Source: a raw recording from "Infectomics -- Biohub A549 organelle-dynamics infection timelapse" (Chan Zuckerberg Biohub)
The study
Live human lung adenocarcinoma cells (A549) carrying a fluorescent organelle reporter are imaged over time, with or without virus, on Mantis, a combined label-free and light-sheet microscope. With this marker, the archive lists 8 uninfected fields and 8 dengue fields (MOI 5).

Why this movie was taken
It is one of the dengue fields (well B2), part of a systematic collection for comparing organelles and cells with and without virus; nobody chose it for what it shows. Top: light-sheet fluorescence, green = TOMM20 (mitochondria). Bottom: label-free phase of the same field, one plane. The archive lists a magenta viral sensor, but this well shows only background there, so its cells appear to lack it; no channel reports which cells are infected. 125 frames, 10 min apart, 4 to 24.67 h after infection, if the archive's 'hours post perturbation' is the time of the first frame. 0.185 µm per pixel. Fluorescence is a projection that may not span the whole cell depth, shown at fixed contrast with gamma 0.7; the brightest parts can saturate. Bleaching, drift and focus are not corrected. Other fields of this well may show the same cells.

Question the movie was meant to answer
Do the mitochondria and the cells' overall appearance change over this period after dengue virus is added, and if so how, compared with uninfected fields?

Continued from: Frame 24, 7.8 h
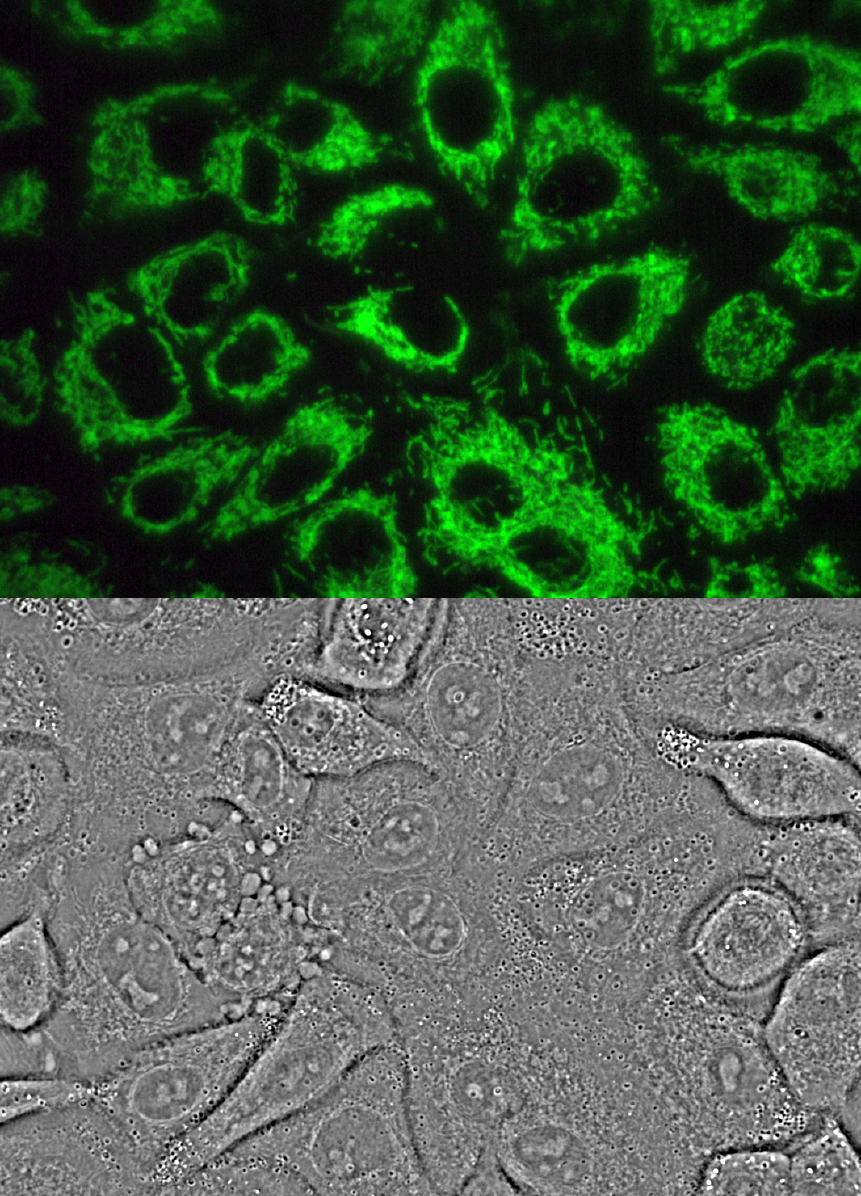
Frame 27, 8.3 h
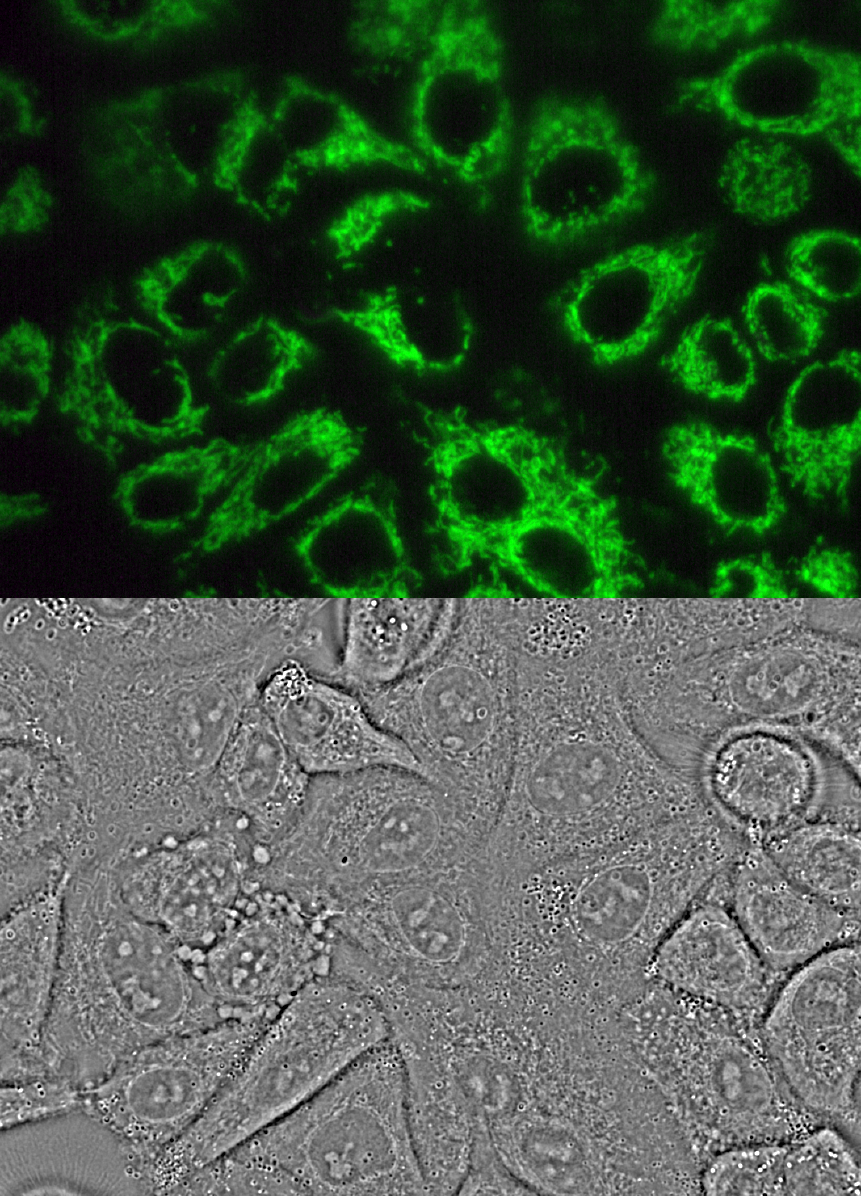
The round cell in the right-hand group divides, and its daughters return quickly to an interphase layout. Two compact bodies with short, scattered mitochondria appear by 8.0 h. By 8.3 h they have flattened into angular cells, with mitochondria ringing a clear nuclear region in each. Unlike the second pair, they show few blebs. The second pair still blebs about an hour after cleaving, but its nuclei and nucleoli remain intact, so delayed cortical recovery still fits better than apoptosis.

Just above, the tapered cell withdraws its granule-filled tip by 8.2 h and is round by 8.3 h. Its mitochondria now fill the former nuclear area as short pieces, so early mitosis is probable. A cell in the lower-left corner also pulls back, perhaps rounding out of view.

The left-edge cell has respread by 8.0 h. It was round for only about 20 min, its TOMM20 signal was dim and scattered then, and mitochondria now curve around a clear region. That course matches the complete divisions seen here, but the field edge hides any sister, so brief contraction remains possible. Interphase networks still show no clear dengue effect; the shortened-looking peripheral tubules come with softer focus.

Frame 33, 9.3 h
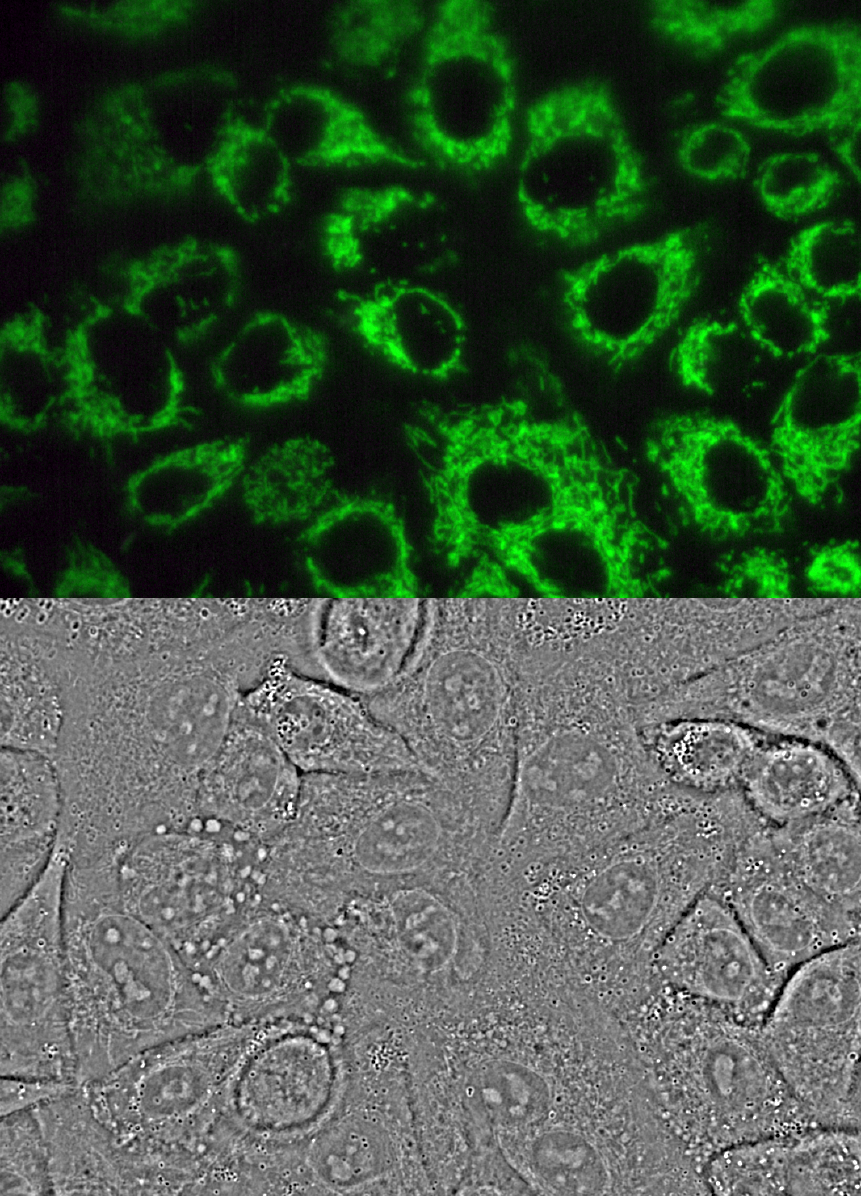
The tapered cell at upper right completes the mitosis suspected at 8.3 h. It is still round at 8.5 h, becomes two bodies by 8.7 h, and by 9.3 h its daughters are flattening, with TOMM20-labelled mitochondria gathered around clear nuclear regions. The daughter nearer the field's centre appears to hold more of the dark granules, perhaps because clustered vesicles were split unevenly.

The spindle-shaped cell at lower left then enters mitosis. It shortens to a lens by 9.2 h and is round by 9.3 h, while short mitochondria spread across its nuclear area, probably after the envelope breaks down. A cell spreads into the gap in that corner, bringing mitochondria with it.

The second pair's bright vesicles persist two hours after cleavage, although both cells are flat with intact nuclei. Active blebs usually retract within minutes, so stable or shed blebs now fit better than my delayed-recovery explanation. Interphase networks remain tubular, with no clear dengue effect.

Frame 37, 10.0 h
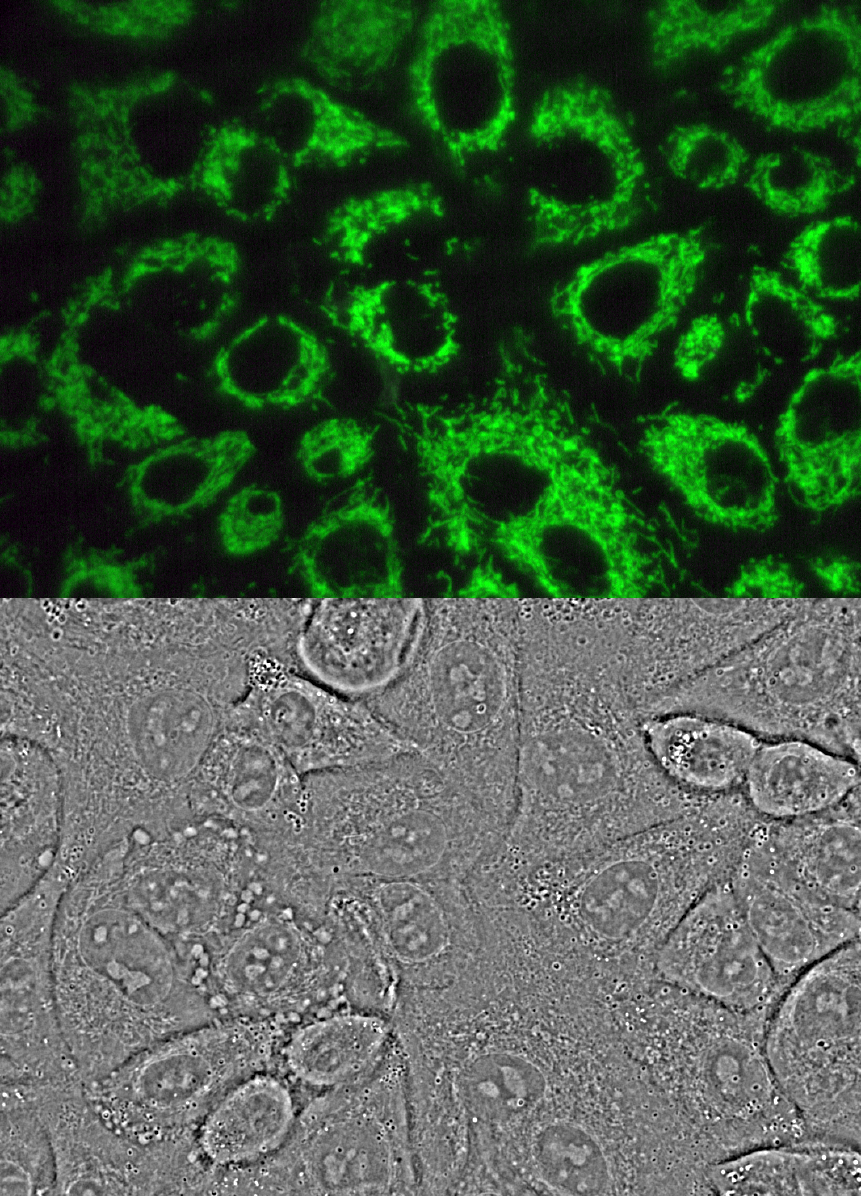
The lower-left spindle-shaped cell completes its division: two round bodies are present by 9.5 h, so cleavage came within about 10 min of its last being seen round. The daughters remain thick, but lengthen into ovals and rebuild their interiors. Short mitochondria still fill both at 9.7 h; by 10.0 h they have vacated a small, clear region in each, probably a re-forming nucleus that excludes them, the upper daughter slightly ahead.

The upper-right daughters are still compact and steep-edged over an hour after cleavage, so the flattening I noted at 9.3 h has stalled or reversed. The vesicles around the second pair persist, perhaps slightly smaller.

A steep ridge forms beside the lower daughter of the first pair, with a faint TOMM20-channel haze there from 9.7 h, probably a folded or ruffling margin.

That daughter's mitochondria and the binucleate cell's outermost ones look shorter at 10.0 h despite sharp focus. Fission is possible, but a shifted imaging depth could do the same, and networks nearby remain tubular, so this is not yet a dengue effect.

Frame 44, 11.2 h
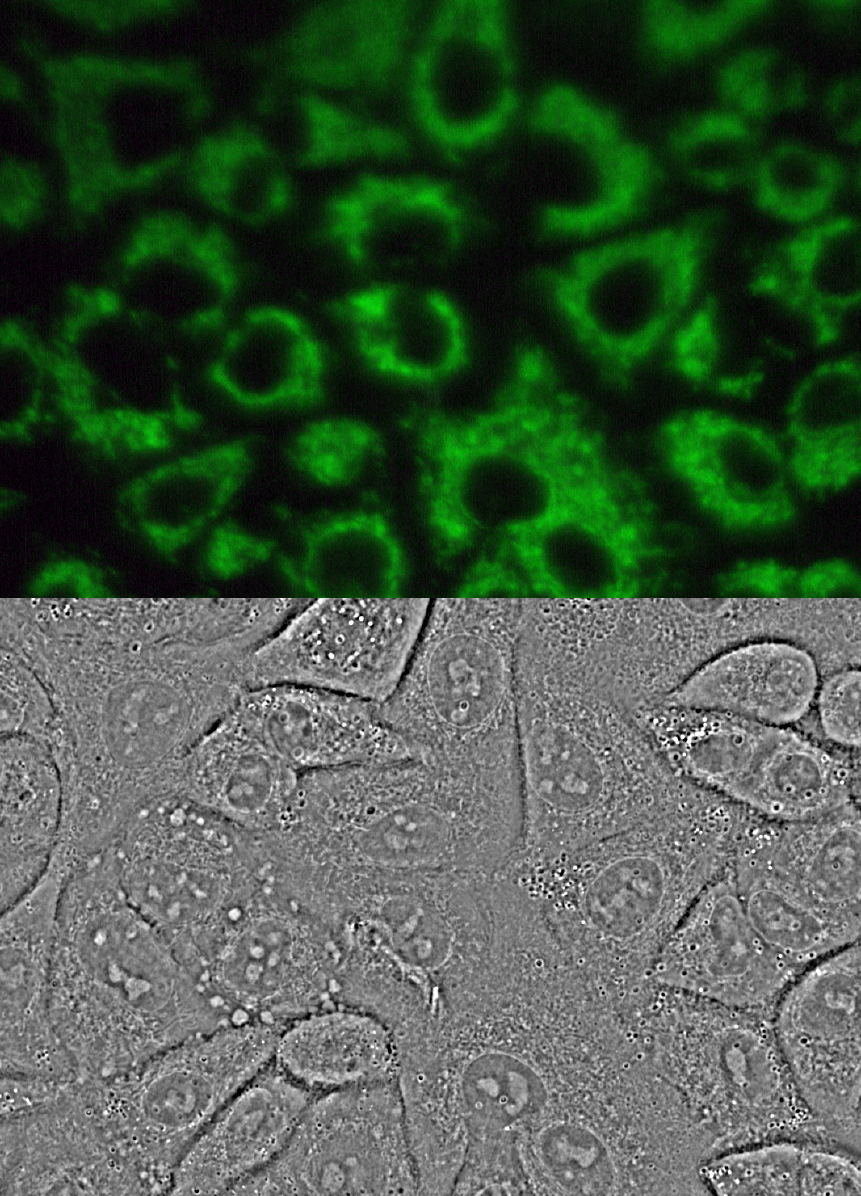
Another flat interphase cell, at upper right, goes through mitosis. It is still flat at 10.3 h, rounded by 10.7 h with mitochondria spread through the former nuclear area, and two bodies by 11.0 h, one largely beyond the field edge. By 11.2 h the visible daughter is drawing out a tapered tip, probably re-adhering.

The previous pair beside it finally flattens, two and a half hours after cleavage, and distinct nuclei with nucleoli appear, so its earlier stall was temporary. At lower left, the lower daughter spreads into a spindle with a clear nucleus, while its sister stays thick, so sisters recover adhesion at different rates. The granule-filled thick cell at the top spreads into an angular shape. The second pair's vesicles become fewer, consistent with slow resorption or loss of shed blebs.

The binucleate cell shows long peripheral tubules through 11.0 h, which weakens the fission I considered at 10.0 h. The smooth mitochondria at 11.2 h reflect fluorescence defocus; no dengue effect is evident.

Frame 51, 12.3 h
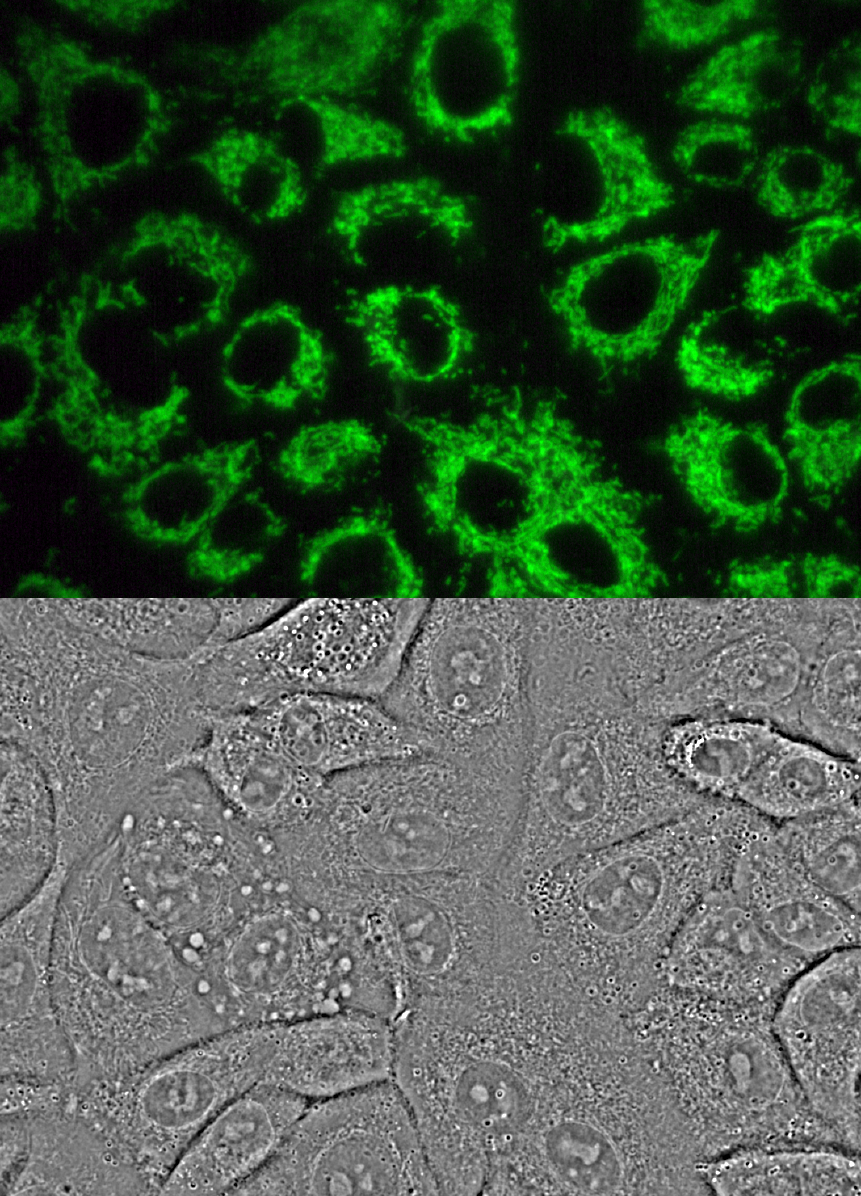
The daughters continue re-spreading, and no new cell rounds up for mitosis. The newest upper-right daughter flattens by 11.5 h, and by 12.3 h it has a distinct nucleus with nucleoli. At lower left, the daughter that stayed thick finally spreads along its neighbours by 12.3 h; its sister's mitochondria now frame a clear nucleus.

The older upper-right pair reverses, pulling in from 11.5 h to a short, steep-edged body. Its two nuclei remain visible, so renewed cortical contraction or crowding by the spreading neighbour is likelier than mitosis or death.

The second pair's bright vesicles are again plentiful by 12.3 h, five hours after cleavage, so the slow loss I suggested at 11.2 h no longer fits; persistent surface blebs or internal vacuoles are possible. Beside the first pair's lower daughter, the folded margin narrows.

With focus restored, the binucleate cell and its neighbours still hold dense tubular networks; shorter pieces in the first pair's lower daughter fluctuate. No dengue effect is clear.

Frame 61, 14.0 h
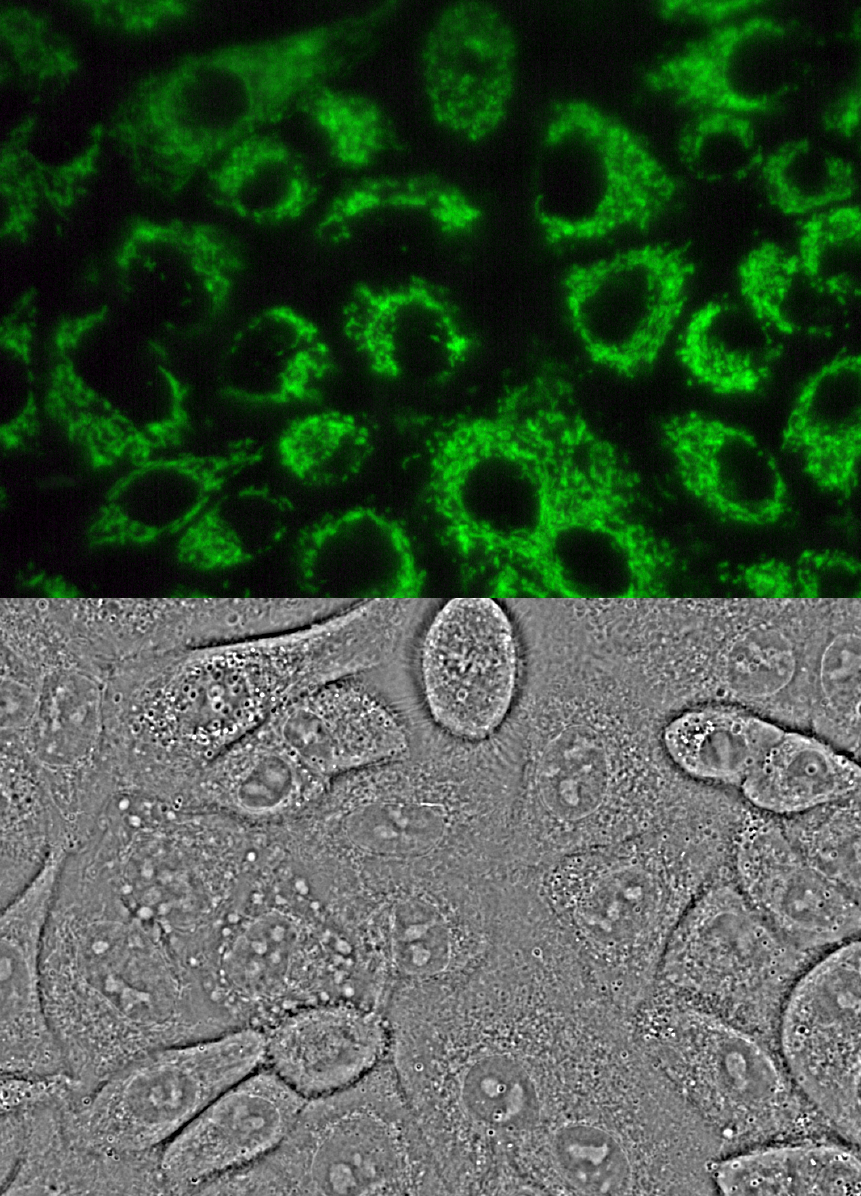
The flat cell at the top of the field, not previously seen to divide, enters mitosis. It is still spread with a smooth nucleus at 13.7 h, has contracted to an upright oval by 13.8 h and is a steep oval by 14.0 h, with short fibres left around its base. Mitochondria now cover its former nuclear area, consistent with envelope breakdown. Beside it, the granule-filled cell moves away and draws out a tapered tail, as in polarised migration.

At lower left, the last daughter to spread contracts again by 13.5 h. A partly clear nuclear region remains, so cortical tension or crowding fits better than another mitosis so soon. The folded margin nearby largely disappears.

The binucleate cell shows no lasting step in mitochondrial length: its connected tubules measure about 4.5 µm at 12.7 h, 6.6 µm at 13.3 h and 5.6 µm at 13.7 h, a swing that depth and motility could explain. Across the field, mitochondria have grown modestly shorter since the start, but uninfected fields filmed in parallel shorten as much by this time. Fission outpacing fusion may accompany crowding or time in culture, and it cannot be credited to dengue.

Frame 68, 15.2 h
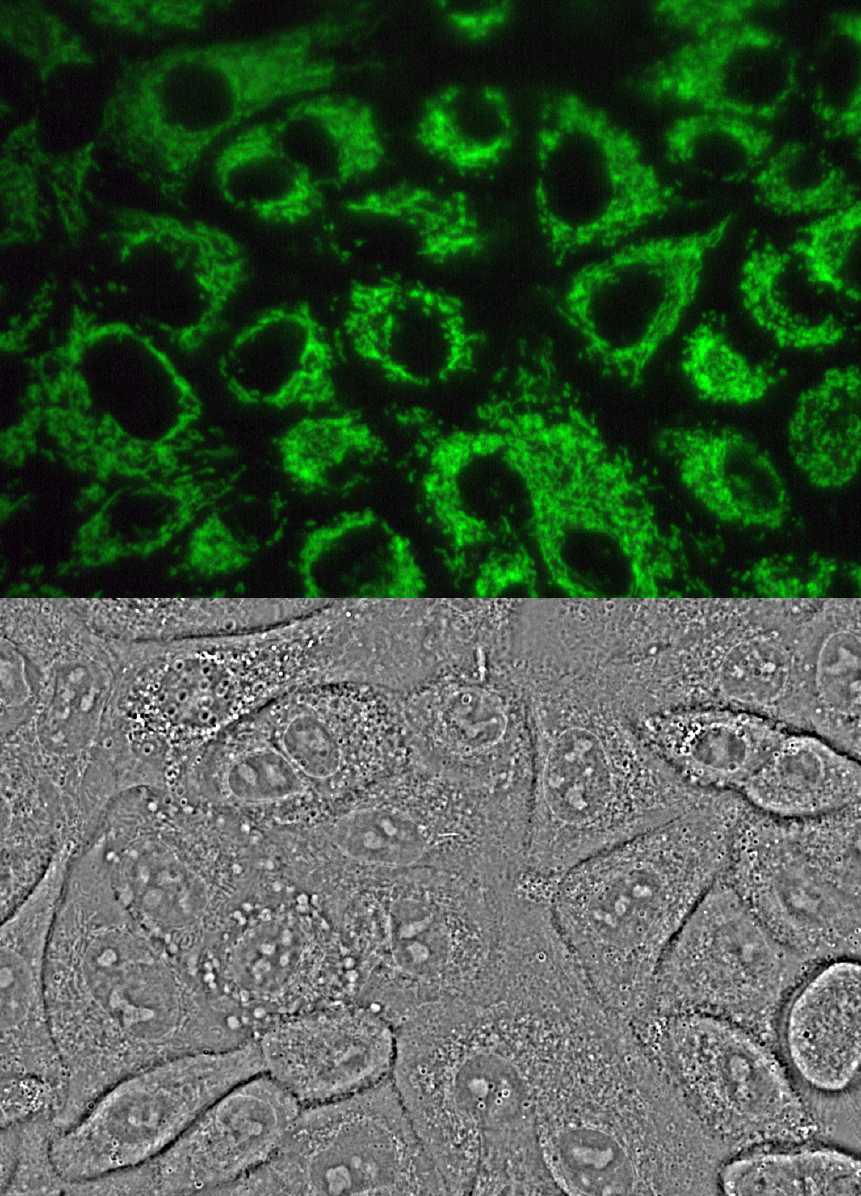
The flat cell at the top completes its division. It is furrowed by 14.2 h, and by 14.3 h its daughters already spread while joined by a narrow bridge. By 15.2 h the visible daughter has a clear, mitochondria-ringed nucleus with nucleoli. A short bright rod left between the sisters is probably the remains of that bridge, whose final severing commonly lags cleavage.

The thick cell at the right edge now enters mitosis: TOMM20-labelled mitochondria spread across its nuclear area by 15.0 h, before it contracts into a compact round body by 15.2 h, consistent with envelope breakdown preceding full rounding.

The polygonal cell left of the right-hand group sharpens its margins and draws a point toward its neighbour; mitochondria align into it, probably along microtubules under polarised tension.

The binucleate cell still has many short, separate peripheral mitochondria at 15.0 h, while the polygonal cell keeps longer tubules at 15.2 h, so cells differ. Uninfected fields filmed in parallel also show shorter mitochondria by this age of the culture. A shift toward fission is therefore possible here, but it is not a dengue signature.

